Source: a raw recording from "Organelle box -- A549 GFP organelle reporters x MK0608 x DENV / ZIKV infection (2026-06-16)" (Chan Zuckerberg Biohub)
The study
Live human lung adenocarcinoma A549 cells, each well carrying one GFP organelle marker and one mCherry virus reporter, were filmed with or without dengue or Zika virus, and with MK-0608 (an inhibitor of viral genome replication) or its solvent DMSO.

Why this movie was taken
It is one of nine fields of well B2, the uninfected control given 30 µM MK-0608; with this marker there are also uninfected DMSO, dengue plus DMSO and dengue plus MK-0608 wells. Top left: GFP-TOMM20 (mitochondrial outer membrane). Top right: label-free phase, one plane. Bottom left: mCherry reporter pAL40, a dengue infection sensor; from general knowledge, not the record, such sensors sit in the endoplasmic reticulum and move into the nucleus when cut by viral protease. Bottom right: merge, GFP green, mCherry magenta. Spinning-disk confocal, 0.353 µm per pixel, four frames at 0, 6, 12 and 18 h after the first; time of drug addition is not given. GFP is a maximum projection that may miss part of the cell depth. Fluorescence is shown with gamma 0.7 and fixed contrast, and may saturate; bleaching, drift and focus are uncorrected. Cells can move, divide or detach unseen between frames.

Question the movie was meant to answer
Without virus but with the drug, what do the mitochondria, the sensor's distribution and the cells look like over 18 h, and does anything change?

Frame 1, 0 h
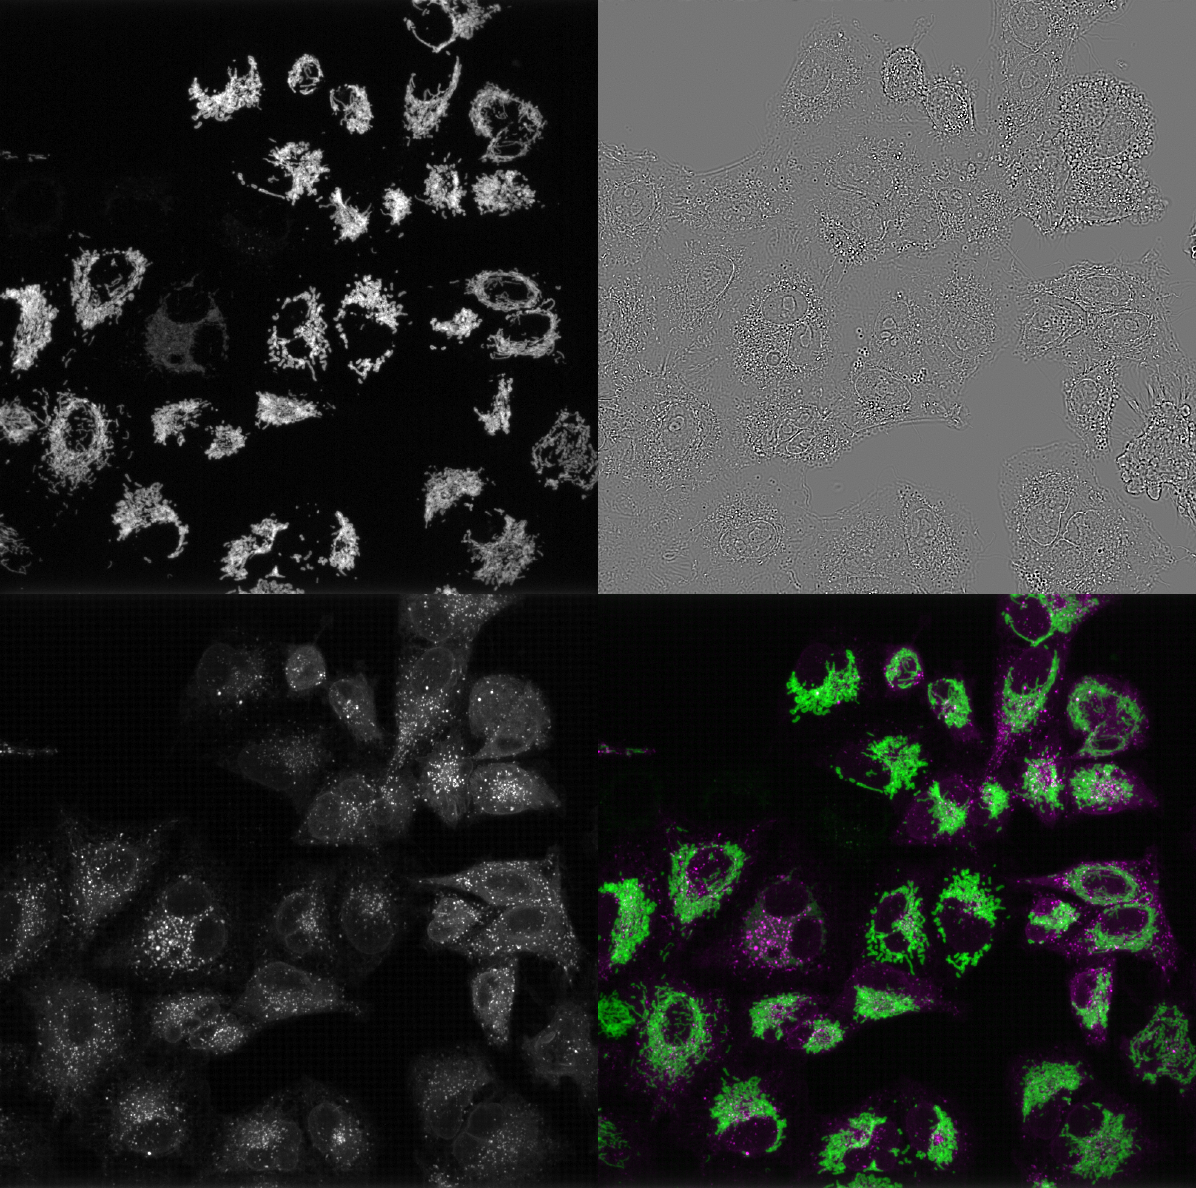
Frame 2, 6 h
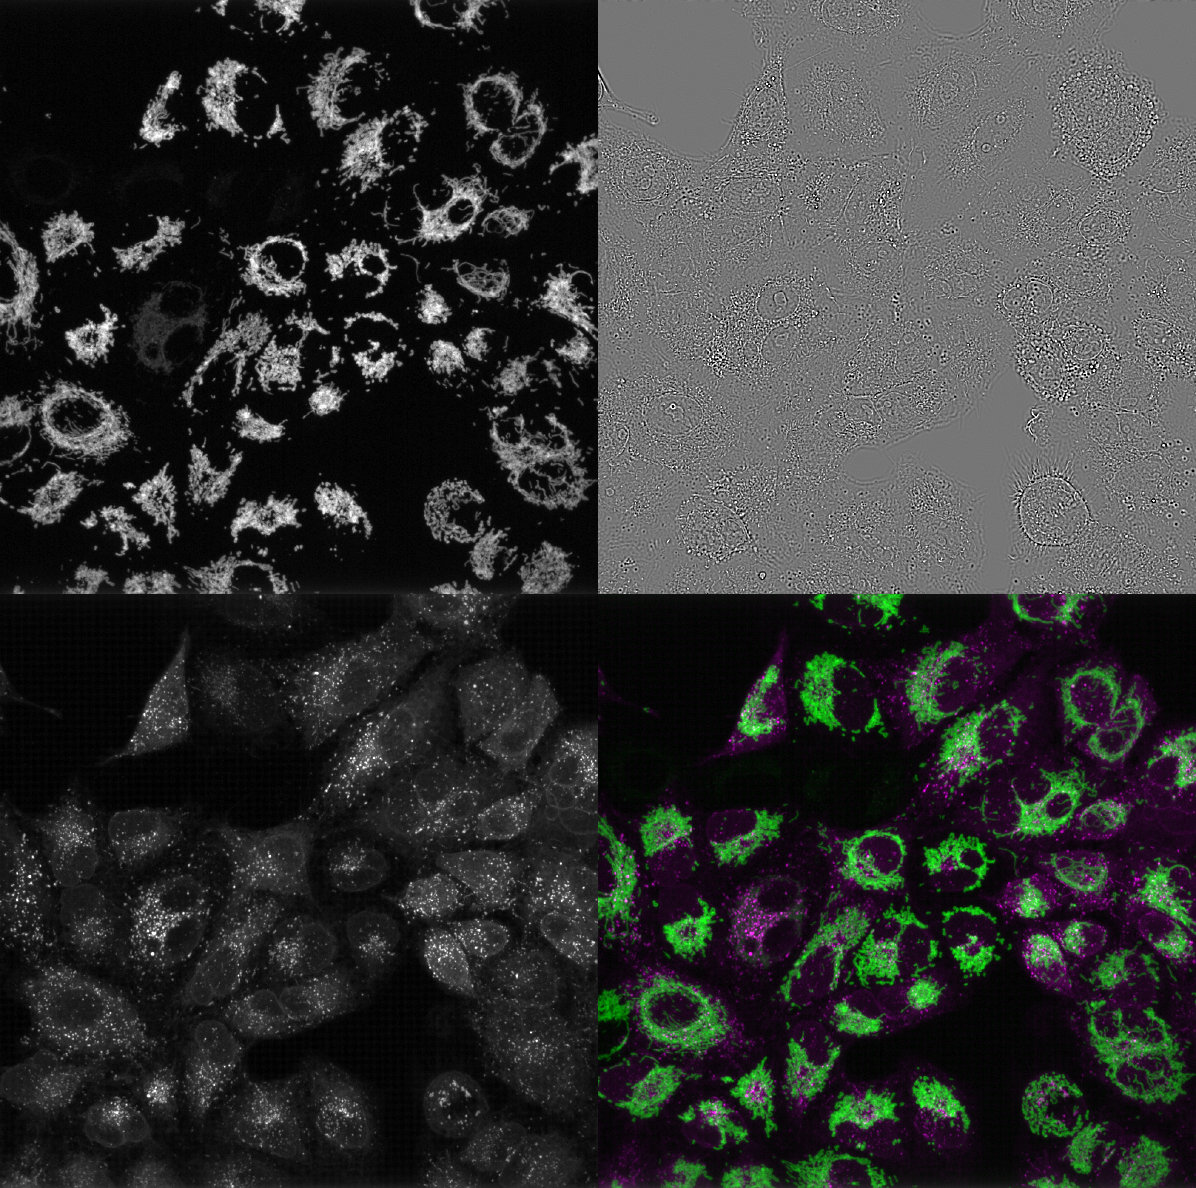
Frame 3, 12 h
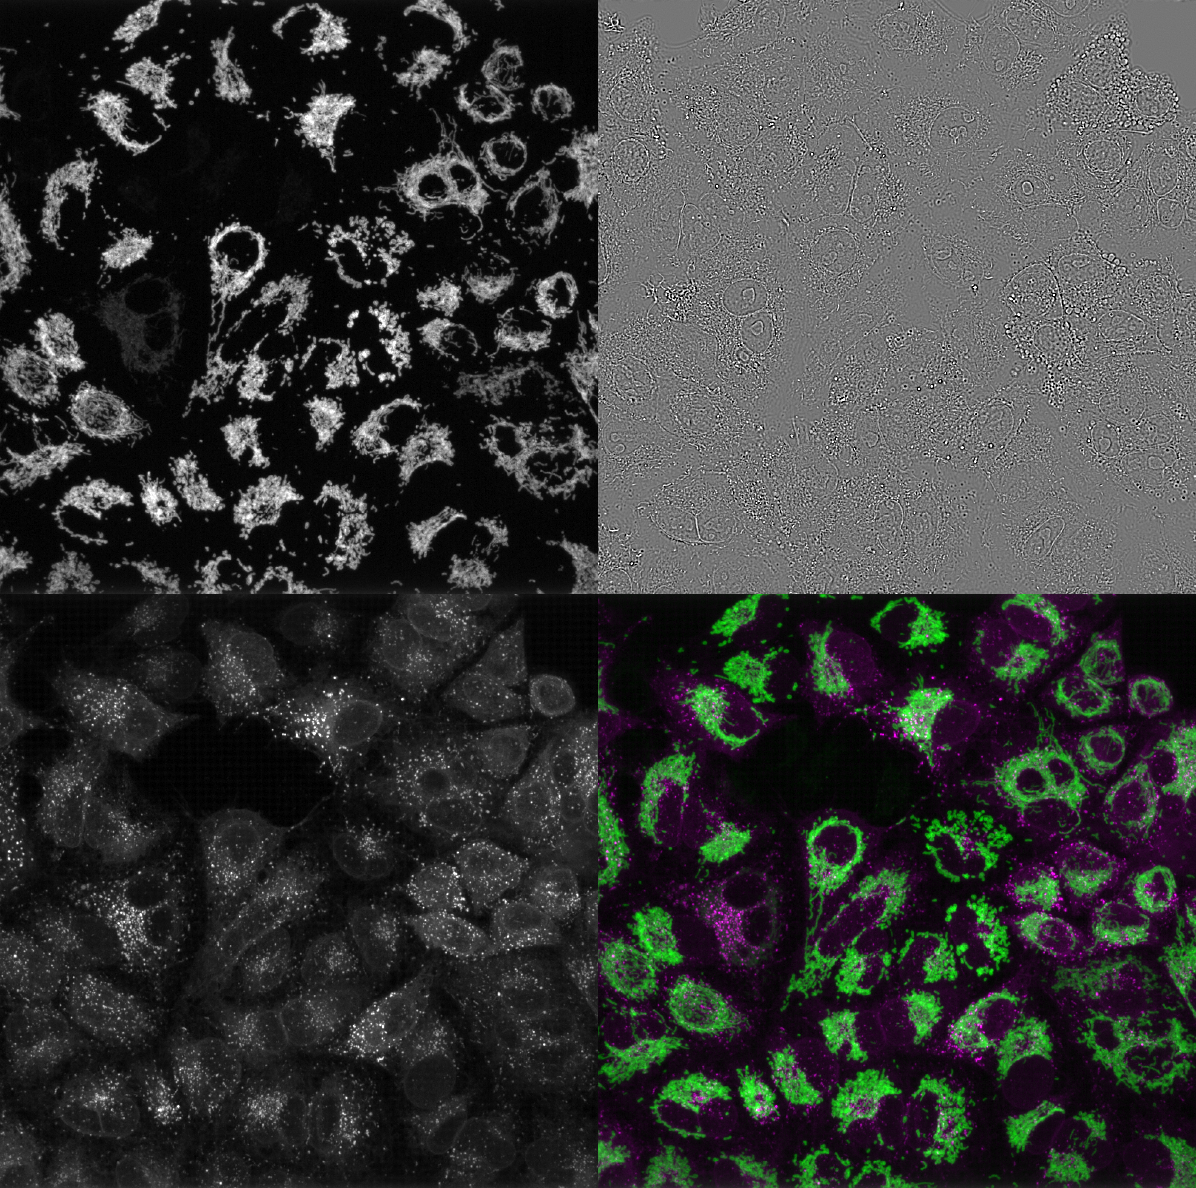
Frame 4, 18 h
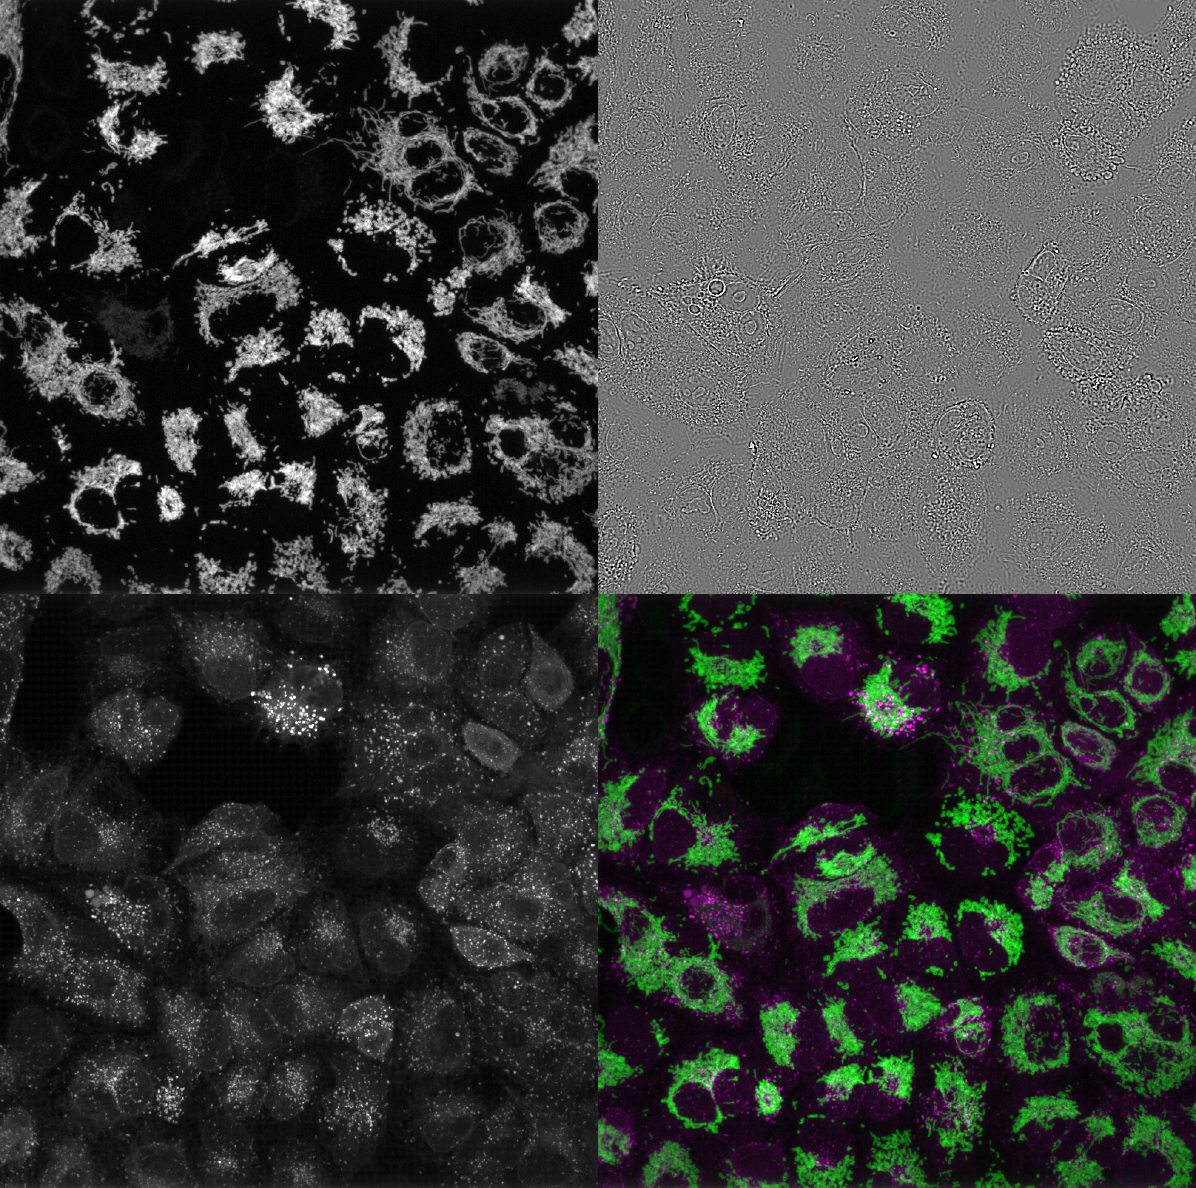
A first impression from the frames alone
Binucleate low-TOMM20 cell contracts and forms vacuole-like bodies with sensor-filled bodies by 18 h. Seen: this cell stays in place with two mitochondria-free nuclear areas and coarse bright sensor puncta in all frames. At 6 h its network also appears to have one or two small round voids away from the main nuclei. At 18 h the network is smaller and phase shows vacuole-like bodies at its edge. Known: acid-resistant mCherry can persist in lysosomes, and failed cytokinesis or fusion gives binucleate cells. Inference: the small voids may be early vacuoles or micronuclei, so endolysosomal swelling could precede contraction by 12 h. The dim GFP could reflect low expression, or TOMM20 turned over by mitophagy while mCherry builds up in lysosomes.

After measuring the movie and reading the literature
Two-nucleus cell shrinks late; vacuoles stay unexplained
In one uninfected, drug-treated lung cancer cell with two nuclei and little mitochondrial label, a small round clear body is present in three frames over 12 hours, and by 18 hours the cell is modestly smaller with round bodies, some filled with the red sensor, at its edge, but nothing shows that the first body leads to the later ones or that the drug is responsible.

Not tested: what the round bodies are, who owns those at the edge, and what caused anything. There is no DNA, lysosome or membrane label, and frames are 6 h apart. A neighbour control for shrinkage was run and is unreliable. All that follows is 1 cell in 1 movie.

The cell is real and odd-looking. It has two nuclei with nucleoli, weak TOMM20-GFP and coarse sensor puncta in 4 of 4 frames. One round hole about 4-5 µm across lies in its mitochondrial network in 3 of 4 frames, with GFP at 6-12% of its surroundings and a phase ring in two; a second method finds it in the same three frames. It is not noise. Being present from the start and not growing, it has no dated onset and does not look like a swelling step.

At 18 h two to four smooth sensor-filled bodies, the clearest about 3 µm wide, and a larger body empty of both labels lie at the upper left edge, with phase rings for the clearest. They are on the opposite side from the old hole, beside dense material present at 12 h. Against my reading, one faint sensor disc is already there at 12 h, before the measured shrinkage. In the last interval the network goes from 454 to 345 µm2 and the nuclei from 124 to 88 and 95 to 73 µm2. A high GFP cut-off gives a steady fall instead, which dimming would produce.

Network GFP drops 28% while bright cells drop 10%. Sensor total rises 11% by 12 h and ends 15% below its start. Since the sensor is not on TOMM20, mitophagy need not load it into lysosomes. Weak-GFP cells occur in both DMSO movies opened, so variable expression is the simpler reading of initial dimness (inference).

Could processing cause it? GFP is a maximum projection that may miss depth, and phase is one plane. These can change apparent area and brightness, hide the hole at 18 h under overlying mitochondria, and superimpose a neighbour's bodies on this cell. They are unlikely to invent a hole, since projection fills holes, or a disc with a matching phase ring. Display gamma was undone before measuring; saturation was about 0.1% of pixels or less.

By eye, 0 of 5 other movies show the combination, while its parts appear in DMSO. The nearest opened paper reports vacuoles in A549 under another compound; lysosomal persistence of mCherry is also published. This is one unusual binucleate cell, ordinary in kind, with no basis for a drug effect or for the proposed sequence.

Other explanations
1. Void a micronucleus (about 45%) or a fluid vacuole (about 45%). Micronucleus: round, excludes GFP as nuclei do, binucleate cell. Against: mCherry inside is about twice nuclear level, though blur from adjacent puncta could do this. Vacuole: an empty phase-ringed body exists at 18 h. Not decided.
2. Endolysosomal swelling precedes contraction. In the reader's strong form, the void as the early vacuole: about 10%; the void does not grow, holds no sensor, lies elsewhere and has no dated onset. In a weak form, sensor-filled bodies starting before shrinkage: about 25%; one faint disc at 12 h supports it, but it may belong to a neighbour.
3. Mitophagy lowers GFP while mCherry collects in lysosomes (about 5%). For: network GFP falls 28% against 10%; mCherry total does rise 11% to 12 h. Against: it ends 15% below the start, the cell is dim at the first frame, and mCherry is on a separate sensor.
4. Focus or projection change gives the contraction (about 20%). Field sharpness holds or rises, nuclear outlines are sharp at 18 h; but the neighbour control is unreliable.
5. MK-0608 toxicity (about 5%): 1 cell, not seen in 3 other drug fields, addition time unknown.
6. Bodies belong to a neighbour or overlying or engulfed debris (about 35%, compatible with the best explanation). For: granular mass at the left edge at 12 h, bodies at or beyond the GFP edge. Against: the clear body abuts nucleus A.
7. Bleaching, flattening or reduced synthesis causes the dimming: not separated.

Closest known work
NEAREST OPENED: PMC9267113 (passages). Same: phase-visible cytoplasmic vacuoles in A549. Differs: caused by Jaspine B within 4 h across a culture; no sensor-filled bodies or binucleate cell in the passages read. Left as new: only one instance of sensor-filled round bodies in an uninfected MK-0608-treated cell, cause untested.
PMC3931630 (passages): mRFP/mCherry keep fluorescing in lysosomes and can be cleaved from fusions there. Same: makes lysosomal mCherry puncta plausible. Differs: lysosomal-protein tags.
PMC9640912 (passages): live dengue ER reporter; uninfected cells show no rise in nuclear signal. Same: sensor class, uninfected control. Differs: U2OS, no vacuoles in passages read.
PMC6199859 (passages): staurosporine makes polynucleated giant A549 cells, not a significant fraction in untreated cultures. Differs: drug and cell size; this speaks mildly against calling binucleation common, though it concerns giant cells.
Not opened, search openings only: PMC4910772 and PMC5355243 (binucleated cells by live imaging); PMC4862633 (7DMA and Zika).

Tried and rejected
Body finder 1: missed the known disc, mostly marked perinuclear texture; rejected. Body finder 2: found the disc, but 0-5 hits per frame everywhere, and of 8 candidate sites viewed outside this cell most were puncta clusters or edges and one a disc; counts not used.
Hole finder: found the void in 3 of 3 frames and, in its strict form, nothing in 5 other movies, but its size limit excluded the A2_2 void seen by eye. The relaxed form gave 15 hits in the other 5 movies plus one elsewhere here, unreviewed, and still missed it. Its zero is not evidence of absence.
Neighbour nuclei: 12 to 18 h areas 116-73, 82-161, 116-135, 101-83, 89-103, 107-78, 114-119, 97-110 µm2; mixed directions and poor outlines, so neither a shared nor a private shrinkage is proven.
Whole-field registration unreliable. A check off-centre and failed; replaced by a check. Hand outlines in a check include some neighbour signal.

